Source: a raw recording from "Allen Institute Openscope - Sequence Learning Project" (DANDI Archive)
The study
Head-fixed mice on a running wheel passively watch three 2 s natural movie clips (A, B, C) while four visual cortical areas are imaged by two-photon microscopy. It asks whether cortical neurons come to predict a learned A-B-C sequence, and whether several areas do so.

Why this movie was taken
It is one recording of many, an excerpt 29 min into a random-order session with grey screens, after three A-B-C training sessions. Awake male mouse 684475, 109 days old, Cux2-CreERT2;Camk2a-tTA;Ai93(TITL-GCaMP6f); primary visual cortex, 270 µm deep. GCaMP6f in upper-layer excitatory neurons brightens when a cell fires. Left: fluorescence. Right: the same field as dF/F against each pixel's median in this clip, black 0% to white +36%; flickering speckle is noise. 142 frames, about 0.42 s apart, 0-59.26 s; 1.21 µm per pixel. Four raw frames averaged per frame, so fast changes are blurred; smoothed, motion-corrected, one plane. Onsets (s): A 4.8, 8.8, 22.8, 42.8, 44.8, 52.8; B 12.8, 20.8, 24.8, 26.8, 30.8, 40.8; C -1.2, 6.8, 10.8, 14.8, 18.8, 28.8, 32.8, 34.8, 36.8, 46.8, 48.8, 54.8, 58.8; grey 0.8, 2.8, 16.8, 38.8, 50.8, 56.8. Running speed 0 throughout.

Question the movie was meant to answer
Which cells change brightness, when, and is there any relation to the clips or grey screen?

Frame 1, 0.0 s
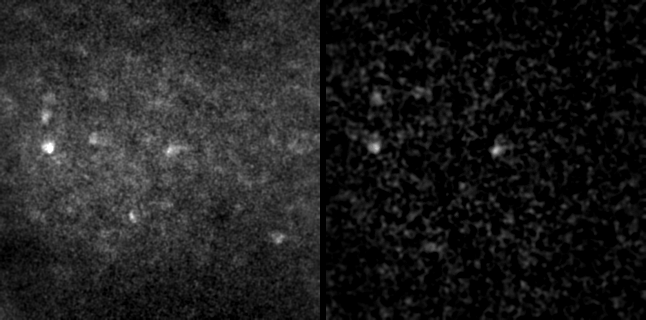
Excitatory neurons of upper primary visual cortex, about 270 µm down in this stationary mouse, are mostly quiet, with only a few carrying raised calcium as clip C plays (it began 1.2 s earlier). In these Cux2-lineage cells, spikes open voltage-gated calcium channels, and calcium binding brightens GCaMP6f; the signal outlasts the spikes by hundreds of milliseconds, so it reports recent firing. Visual input arriving through the thalamus, local recurrent excitation, inhibition and feedback from higher areas together decide which cells fire. Sparse firing is typical of these layers in other work. The diffuse glow between somata is probably neuropil: dendrites and axons blended with out-of-focus cells.

Two neurons stand clearly above their own medians, one at the left of the field and one near its centre, and a third above the left cell is weakly raised. By contrast, the small bright cell below centre and the one at lower right stand out in raw fluorescence but not in dF/F, so they are near their usual level, perhaps from high indicator or resting calcium.

One frame cannot show whether C drove these cells or they fired spontaneously. The random order, with grey screen due at 0.8 s, will test whether activity follows a particular clip, its offset, or neither.

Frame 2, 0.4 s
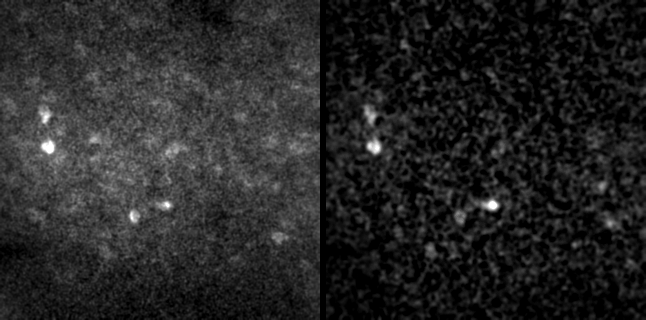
Activity is passing between individual neurons while clip C is still playing (about 1.6 s in), rather than the population rising together. A cell just below centre, at baseline a frame ago, is now the strongest responder, at or near the top of the dF/F scale, so it probably fired a burst of spikes within the last 0.4 s. The faint extension on one side could be a proximal dendrite or a dim neighbour. The small bright cell beside it has risen weakly above its usual level.

The left neuron has brightened further, which suggests continued firing. Above it, the weakly raised cell has faded and a different neighbour, lying between the two, has risen. The centre neuron has fallen almost to baseline, a decay fast enough for GCaMP6f once spiking stops.

Staggered timing would fit cells tuned to different moments of the clip, but spontaneous firing would look the same in one presentation. Grey screen has not begun, so it cannot explain these changes.

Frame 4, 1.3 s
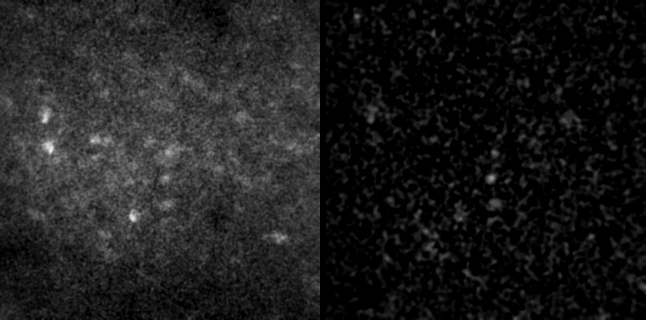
Activity has handed over once more and then largely subsided as clip C gave way to grey screen at 0.8 s. Around the switch, the neighbour above the left cell became the strongest responder, while the left cell, bright just before, fell to about half its level. The cell below centre was still strongly raised, and another just above it had begun to rise. By 1.3 s, half a second into grey, all have fallen, with that last cell and, more faintly, the one below it and the upper neighbour still up.

The tissue glow also dims by about 2.5% across the field, which could mean less neuropil activity or a slight change of depth; one transition cannot tie it to loss of the clip. No sideways shift of the field accompanies the drop, so individual cells probably dim because spiking stopped and calcium was pumped out.

The left cell was already falling at the switch, too early for grey to explain it. One transition cannot separate clip offset from spontaneous decline. The screen now stays grey until A at 4.8 s, which will show whether firing needs a clip.

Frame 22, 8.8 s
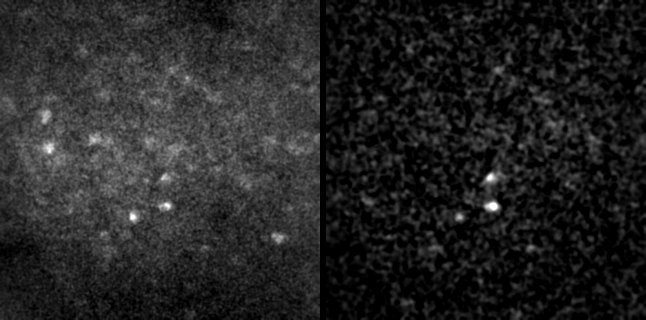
Different neurons fire under grey screen and under clips, and one pair repeats late in clip C. Grey lasted unbroken from 0.8 to 4.8 s. Within it, the lower-right neuron fired strongly by 2.5 s and the small bright cell by 2.9 s, about 2 s after the clip ended, and both stayed near the top of the dF/F scale past 4 s, so the circuit can drive sustained firing without a clip. A cell left of centre joined from 4.2 s. Both main cells were fading within 0.7 s of A's onset, but the small cell fired again at 8.0 s, 1.2 s into C, so it is not specific to grey.

A right-hand neuron rose late in A, was nearly quiet at 7.1 s, and fired harder by 7.6 s, 0.8 s into C. C cannot explain the first burst but could have triggered the second.

At 8.8 s, the cell below centre and the one above it are bright again, as around the previous C's end. Late-C tuning is plausible, but the upper one also fired alone at 5.5 s, early in A, and two presentations could coincide by chance.

The tissue glow was as dim in A at 6.3 s as under grey, so it does not simply follow loss of the clip.

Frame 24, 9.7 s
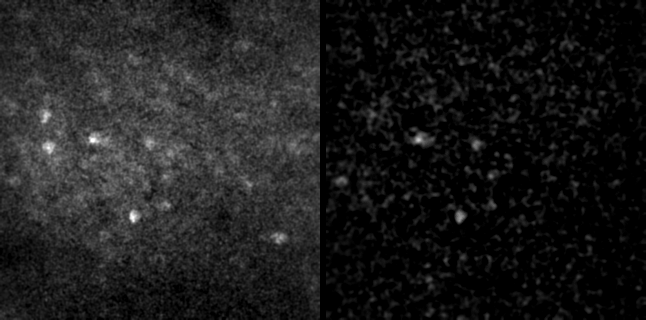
As clip A replaces C, a new set of neurons fires while the late-C pair below centre falls quiet. By 9.2 s, about 0.4 s into A, four cells have risen: one about 25 µm from the centre neuron (the near-centre neuron), one farther left, another above that and one toward the left edge. The centre neuron of the opening C is not among them. This delay leaves time for retinal input to reach cortex and GCaMP6f to brighten, so A's opening images, or the abrupt scene change, could have recruited them; shared spontaneous input could do the same. None was clearly raised at this delay in the A at 4.8 s, so any drive is unreliable.

The responses then diverge. By 9.7 s the upper and left-edge cells are back near baseline and the near-centre neuron is fading, but the cell farther left has brightened further, suggesting longer or later firing. The pair fades in two steps to nearly baseline, as expected if spiking stopped around C's end and calcium was then cleared.

The small bright cell, near its usual level at 9.2 s, rises again at 9.7 s. It also fired under grey and in C, so it is not selective for A. The A at 22.8 s will test the rest.

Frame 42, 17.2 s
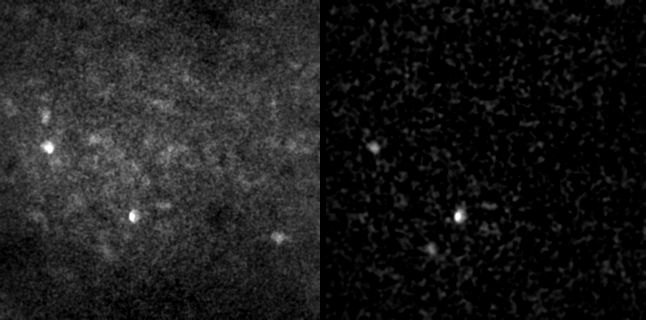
Several neurons burst together in C, then the left neuron dominates B and the next C, and the small bright cell takes over around the start of grey. At the A-to-C switch (10.9 s) no cell was clearly raised. At 11.8 s, 1.0 s into C, a cell at the upper left edge, one left of centre, the small bright cell and its neighbour fired together, and most were down again by 12.2 s. C or a passing shared input could explain so brief a group response.

During B the left cell rose by 13.4 s, saturated dF/F at 13.9 s and sank to near its median by 15.6 s. It saturated again from 16.0 to 16.8 s, from 1.2 s into the next C, so this needed new spikes. It was also active late in the first C, but silent in the C at 10.8 s; any C drive is unreliable, perhaps depending on recent input or cortical state. The late-C pair stayed quiet in the C at 10.8 s, and only its lower member rose faintly at the end of the next, weakening that idea.

At 17.2 s, 0.4 s into grey, the left cell has faded to about half and the small bright cell is near the top of the scale. Its rise began by 16.4 s, before grey, so grey did not start it, and it had also fired strongly in B at 13.9 s. The lower-right cell is still at its median.

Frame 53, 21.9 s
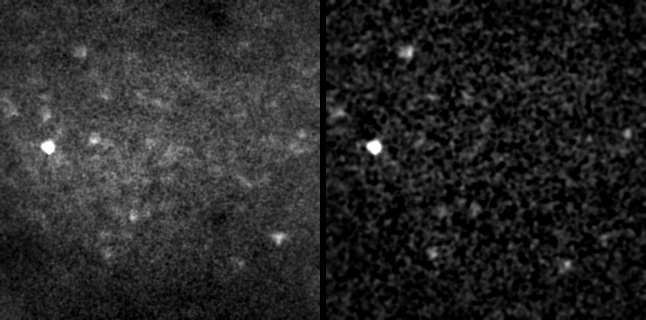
Grey screen again brings strong firing in the lower-right cell, alongside the already active small bright cell, and then clip B brings back the left cell. The lower-right cell goes from its median at 17.2 s to strong firing by 17.7 s, 0.9 s into grey. By 18.1 s both cells saturate dF/F, with a cell near the top and weaker ones at either side. Release from clip-driven inhibition, or an offset response, could explain the lower-right cell, but not the start of the small cell's rise, which preceded grey.

A cell left of centre begins to brighten at 18.5 s and peaks at 18.9 s, too soon after C's onset at 18.8 s for C to have driven it; it also fired late in the first grey spell. By 20.2 s nearly all cells are quiet except the slowly fading lower-right one. The late-C pair stays at baseline through this C, which weakens its proposed tuning.

The left cell rises from baseline by 21.4 s, 0.6 s into B, and saturates at 21.9 s, its second B in two, though it also fires in some Cs. The cell near the top fires with it. The tissue glow has risen by about 5% since the end of C, probably reflecting broader neuropil activity or a small change of depth.

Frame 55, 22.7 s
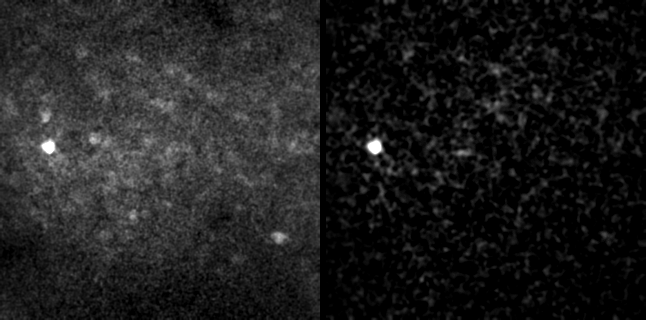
The left cell fires at least twice during this B. It fell well below saturation by 22.3 s, then saturated dF/F again at 22.7 s, 1.9 s into the clip. Calcium had time to be partly cleared between bursts, so the second rise needs new spikes, not lingering indicator signal. A slight shift in focus could exaggerate the dip, but the cell near the top of the field stayed bright through it. Clip A has not started, so it cannot explain the second burst. The left cell was also raised late in the previous B, which fits B drive at more than one moment, though spontaneous bursting remains possible.

Its companions did not follow. The upper cell faded by 22.7 s, and several weak responses left of and above centre at 22.3 s were brief. The background is dimmer while B still plays, so less neuropil activity, or a small focus change, can occur without grey. A's onset at 22.8 s now tests the A-recruited group.

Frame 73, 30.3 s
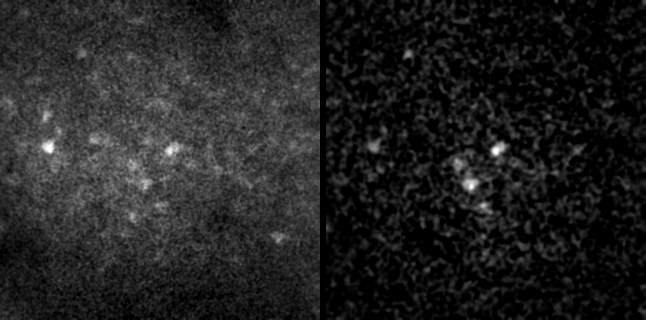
Visible firing disappears during one B, then returns in different cells during the next B and the following C. At 23.5-24.4 s, in the middle of A, the near-centre neuron that fired in the A at 8.8 s is raised again, with the cell above and to its left. The other members are not clearly raised, so the A-recruited group repeats only in part.

The left cell, still raised at 24.0 s, is at its median from 25.2 to 26.9 s, when no cell is clearly active, so B does not drive it reliably. In the next B, at 27.7 s, it and the cell near the top are bright together, about 1 s in, as in the B at 20.8 s. The silent B between them may reflect adaptation, low excitability or chance.

The small bright cell saturates dF/F at 28.2 s, 1.4 s into that B, so neither grey nor C can explain the burst. In C, the left cell saturates again at 29.8 s, and by 30.3 s, 1.5 s in, the centre neuron fires strongly; it was also active at about this moment of the first C. Two cells below and to its left rise with it. They lie at least 25 µm from the late-C pair, so they are other neurons and do not support that pair's tuning.

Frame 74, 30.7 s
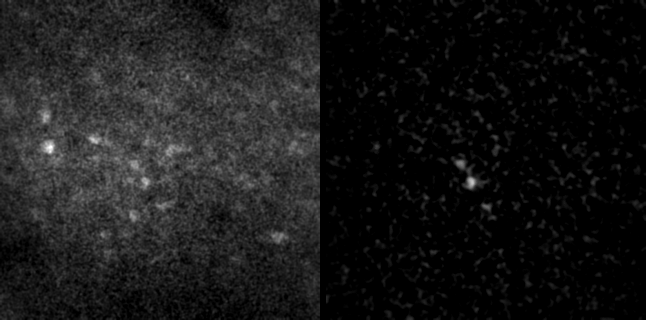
Two neurons below and left of the centre one outlast the other active cells as clip C reaches its last 0.1 s. The lower has dimmed but remains the strongest, the upper nearly holds its level above the surrounding tissue, and a faint cell below them is still visible. With GCaMP6f decaying over a few hundred milliseconds, the upper cell at least probably kept spiking after 30.3 s. These are not the pair that fired around the C endings at about 0.8 and 8.8 s, which is not clearly raised here, so the close of C recruits different neurons on different presentations, and late-C tuning of that first pair loses support.

The centre neuron, by contrast, has gone from near the top of the dF/F scale to baseline, so it probably fired only a brief burst. The left and top cells have faded too. The tissue glow drops by almost 4%, so falling neuropil activity or a slight change of depth may add to these declines. All this happens before B begins at 30.8 s, so the clip change cannot explain it.

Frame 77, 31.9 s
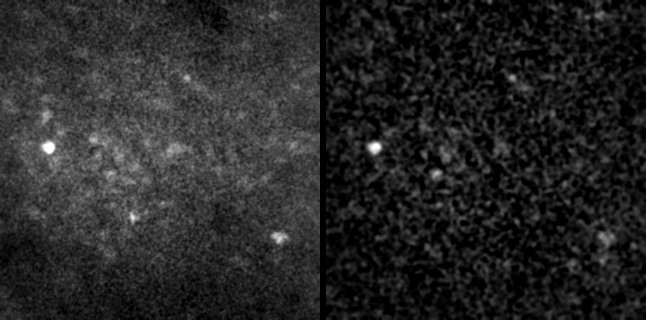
Clip B's start replaces the activity at the end of C with strong, sustained firing in the left cell. This neuron saturated dF/F midway through C but was near its median just before the clip change; it is bright by 31.1 s, about 0.3 s into B, and reaches the top of the scale at 31.5 and 31.9 s. Holding that level probably takes repeated spiking, although saturation hides any separate bursts. It has now fired in four of five Bs, which strengthens a B preference, but it also fires in some Cs. The rise is early enough that B's opening images or the scene change could have triggered it, as could spontaneous firing.

The two cells that outlasted C's end fall almost to baseline by 31.1 s, within one frame, which fits loss of C's drive or simply the end of a burst.

The tissue glow then rises by about 5% across the field, suggesting broader neuropil activity or a small focus shift. By 31.9 s a cell left of centre, another in the upper field and the lower-right cell are weakly raised, so the last is not strictly tied to grey.

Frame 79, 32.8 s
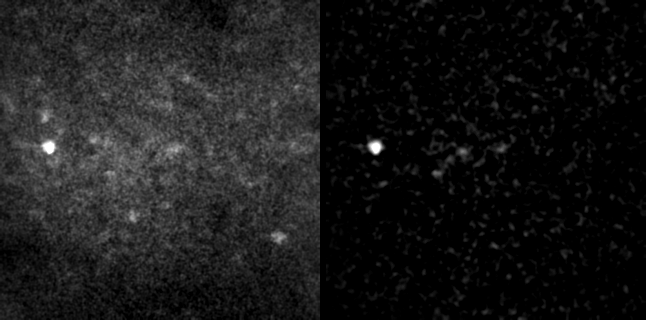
The left cell keeps firing to the end of B, and probably fires a fresh burst late in the clip. Its dF/F slips slightly below saturation at 32.4 s, then saturates again at 32.8 s while the surrounding tissue dims, so a general brightness change cannot explain the rise. The same dip and recovery came about 1.5 and 1.9 s into the B at 20.8 s, so this cell may respond to a late moment of B as well as an early one. The dip is much smaller this time and slight movement could contribute to it. C begins only at 32.8 s, too late to drive the rise.

Its companions drop out again: the lower-right and top cells fade by 32.4 s, and the cell left of centre weakens by 32.8 s, when two cells near the centre are only faintly raised. The background also dimmed late in that earlier B, which could reflect falling neuropil drive at the same point in the clip, or a focus shift.

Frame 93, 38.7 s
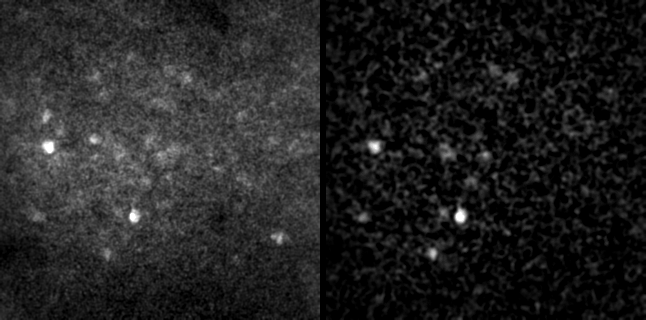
Three consecutive presentations of C recruit different neurons, so this circuit does not replay one fixed response to the clip. The left cell, saturated at the end of B, dims at first, then climbs back to the top of the dF/F scale at 34.5 s, 1.7 s into the first C, so it must have fired again during that clip. It falls to its median by 36.6 s and fires once more from 38.2 s, 1.4 s into the third C. Late in the second C, a previously quiet upper-left cell fires a strong, brief burst at 36.6 s and is back at baseline by 37.0 s.

The small bright cell then saturates dF/F from 37.8 s, 1.0 s into the third C, with weaker neighbours around it by 38.7 s. Grey starts only at 38.8 s, so release from clip-driven inhibition cannot explain this firing, and the cell's link to grey weakens. The late-C pair shows no clear recurrence near any of the three endings, further weakening its tuning. The tissue glow rises by 38.7 s, also before grey, suggesting broader neuropil activity or a focus shift.

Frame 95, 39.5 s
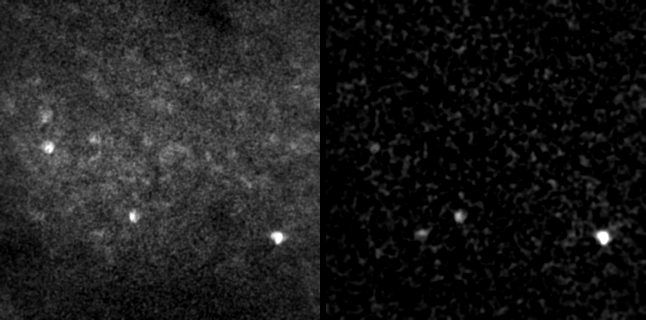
Grey screen again brings strong firing in the lower-right cell, while the neurons active late in C wind down. The lower-right cell is still close to its median at 39.1 s, 0.3 s into grey, then saturates dF/F by 39.5 s, so it probably fired a burst within one frame. It has now fired strongly in all three grey periods so far, always after a delay of 0.7-1.7 s, and only weakly in B. Release from clip-driven inhibition or an offset response would fit, though three cases with different delays do not exclude spontaneous firing.

The small bright cell fades through the same switch, having peaked before grey. The two cells therefore overlap without sharing one trigger, and the grey link now rests mainly on the lower-right cell.

The left cell brightens to saturation at 39.1 s, then falls to about a third of that by 39.5 s, suggesting that spiking stopped early in grey. The tissue glow dims slightly too, so lower neuropil activity or a focus shift may add a little to its drop.

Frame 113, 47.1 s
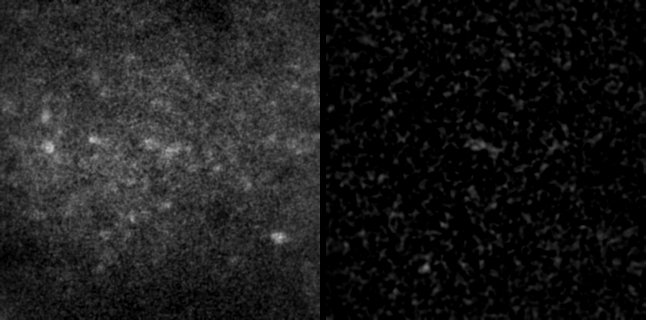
Active neurons change with the screen: the lower-right and small bright cells give way to the left cell in B, then to neurons near the centre in A. The small bright cell rebrightened by 39.9 s, so its fade was not final. The lower-right cell stays near the top of the dF/F scale through 42.4 s, 1.6 s into B, and is still raised at 45.0 s, probably too long for GCaMP6f decay alone, so grey does not strictly gate its spiking.

The left cell saturates by 41.6 s, 0.8 s into B, and a neighbour joins at 42.0 s. The left cell has now been active in five of six Bs.

By 43.3 s, 0.5 s into A, a cell left of the near-centre neuron fires strongly, though it was not in the group that fired at 9.2 s, and the near-centre neuron is weakly raised. It is nearly quiet at 44.6 s, then gives its strongest response so far at 45.4 s, 0.6 s into the next A. It has now risen in the As at 8.8, 22.8, 42.8 and 44.8 s, so its A preference gains support. The lower cell of the late-C pair also fires at 45.4 s, in A, so it is not C-specific. At 47.1 s, C has recruited little.

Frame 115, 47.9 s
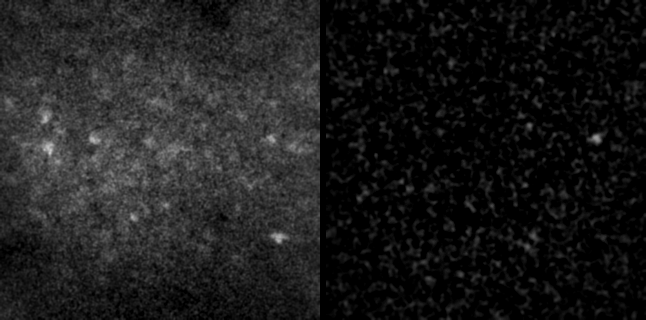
Clip C now recruits two neurons briefly against an otherwise quiet population. By 47.5 s, 0.7 s into C, a right-hand neuron has gone from near its median to about two-thirds of the dF/F scale, so it probably fired a short burst. The near-centre neuron, at most faintly raised at 47.1 s, brightens less. By 47.9 s it is back at baseline, while the right-hand one has dimmed but remains clearly raised. A larger calcium load still being cleared, or a few later spikes, would explain that difference.

The right-hand neuron is the one that was bright at 7.6 s, 0.8 s into another C, and it was modestly raised at the same delay in the C at 14.8 s. The matching delay hints at a mid-C response. Before both stronger bursts, however, it also rose late in the preceding A and then dipped, and it stayed quiet in most other Cs, including one that followed A at 10.8 s, so any drive is unreliable.

The left and lower-right cells stay near their usual levels despite bright raw fluorescence, so C engages neither here.

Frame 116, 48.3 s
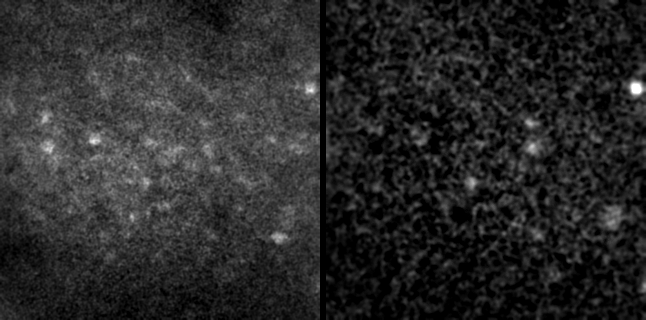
Clip C, now 1.5 s in, has moved activity to another set of neurons. A cell at the right edge, at its median at 47.9 s, saturates dF/F and stands out as a soma-sized spot in raw fluorescence, so it probably fired a strong burst within 0.4 s. It also fired through much of the B at 12.8 s and in no earlier C here, so C tuning is unlikely to be exclusive and spontaneous firing is equally possible.

The right-hand neuron has meanwhile fallen almost to baseline, which favours clearance of calcium from a short burst over continued spiking.

Two neighbours right of centre rise more modestly, the upper from a faint signal and the lower from baseline. A weakly raised cell just below centre is the lower of the two that fired 1.5 s into the C at 28.8 s. It therefore repeats at the same moment of C, but weakly, without its companion, and after staying quiet at that moment in the Cs between.

The tissue glow rises by about 4%, the largest rise so far, with a diffuse patch above the quiet lower-right cell, suggesting broader neuropil or out-of-focus activity, or a focus shift.

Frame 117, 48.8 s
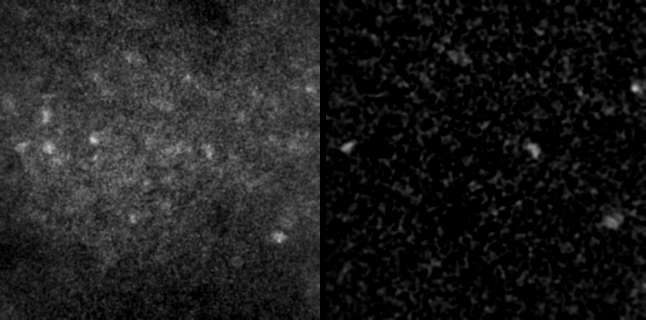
The late-C burst is ending, and a few neurons remain active as this C gives way to another C at 48.8 s. The right-edge cell has dropped from saturation to a moderate level, as expected if it stopped spiking and calcium is being cleared. Of the two neighbours right of centre, the upper is back at baseline, but the lower holds its level even though the tissue glow has dimmed, so it probably kept firing. A cell near the left edge rises from baseline and also brightens in raw fluorescence, too early for the new C to have driven it. It lies well away from the left-edge cell that fired with A at 9.2 s, so it is newly recruited.

The cell just below centre has faded by C's end, sooner than in the C at 28.8 s, and the late-C pair of the first Cs is not clearly active, so support for late-C tuning stays weak. The diffuse patch above the lower-right cell persists while the surrounding tissue dims, which favours a local source, such as an out-of-focus soma or dendrites, over a general brightness change.

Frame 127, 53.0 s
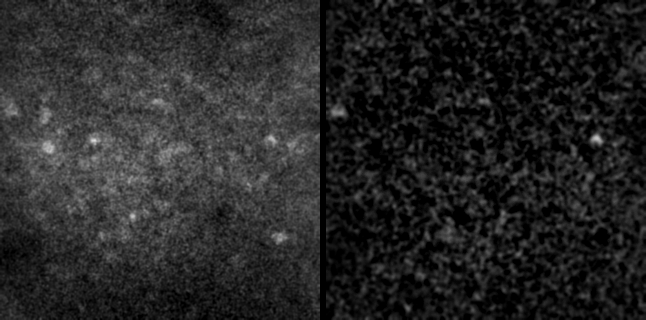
Visible firing in the upper layers collapses during this second C, then returns in single neurons under grey. The cells left active by the previous C are at baseline by 49.6 s, and no cell is clearly raised from 49.6 to 51.3 s, so C drives few strong bursts here, although isolated spikes could go unseen. Adaptation to back-to-back C or low excitability could explain the silence.

The small bright cell comes close to the top of the dF/F scale at 51.7 s, 0.9 s into grey, and is nearly back to baseline at 52.1 s, which suggests a brief burst. Its link to grey gains support, but the lower-right cell stays near its median, weakening the idea that grey recruits it reliably. A right-hand cell rises modestly at 52.1 s.

At 53.0 s, 0.2 s into A, the right-hand neuron that fired at 47.5 s in C and the upper left-edge cell that fired at 11.8 s in C are raised. A could have triggered them only with rapid recruitment, and neither is specific to A; spontaneous firing is equally possible. The tissue glow rises too, suggesting neuropil activity or a focus shift. The near-centre neuron has not joined yet.

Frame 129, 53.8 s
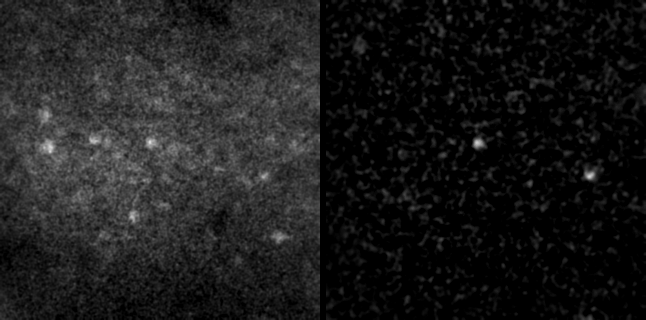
Clip A now drives, or at least coincides with, strong firing in the near-centre neuron, while the first cells seen in this clip fall silent. The near-centre neuron rises from its median by 53.4 s, 0.6 s into A, and stays bright at 53.8 s although the surrounding tissue dims, so it probably spiked over more than one frame. The same cell rose about 0.4-0.7 s into the As at 8.8, 22.8, 42.8 and 44.8 s, making this five of six, so its A preference gains support. The other cells of the group at 9.2 s do not clearly join, so the repeat belongs to one neuron rather than to an ensemble.

The right-hand and upper left-edge cells seen at 53.0 s are near baseline by 53.4 s, suggesting short bursts. A weak cell below and left of centre also comes and goes.

By 53.8 s, 1.0 s into A, a second right-hand neuron, below the first, fires strongly. Its later start would fit a later moment of the clip, or chance, since it was not seen in earlier As.

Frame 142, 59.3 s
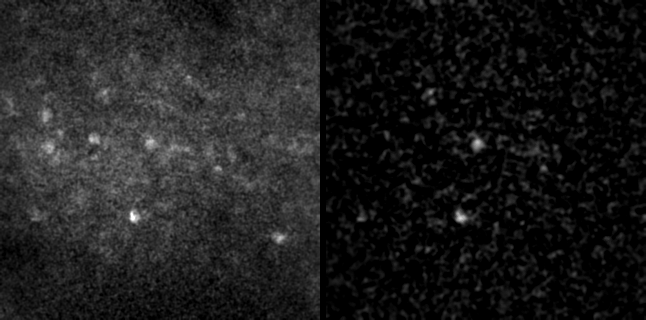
Grey screen again coincides with a strong burst in the small bright cell, after clips A and C leave the population nearly silent. The near-centre neuron and the second right-hand neuron are almost at baseline by 54.6 s, before A ends. During the next C, only the near-centre cell and one near the top are faintly raised at 55.5 s, and the late-C pair is not evident at 56.3 s.

The small bright cell is strong by 57.2 s, 0.4 s into grey, and saturates dF/F at 57.6 s while the lower-right cell rises only weakly. The small cell has now been active in all five grey periods, but in two of them its rise began before grey, and it also fires strongly in some Bs and Cs, so grey favours its firing without being required. It dims by 58.4 s, then re-brightens at 58.8 s around C's onset and is still raised 0.5 s into C, so it fired fresh spikes.

The near-centre neuron, at its median at 58.4 s, is raised again by 59.3 s, 0.5 s into C. It has risen at a similar delay in five As and, usually more weakly, in several Cs, but never clearly after B or grey onsets. That argues against a response to any scene change, though few repeats leave room for chance.

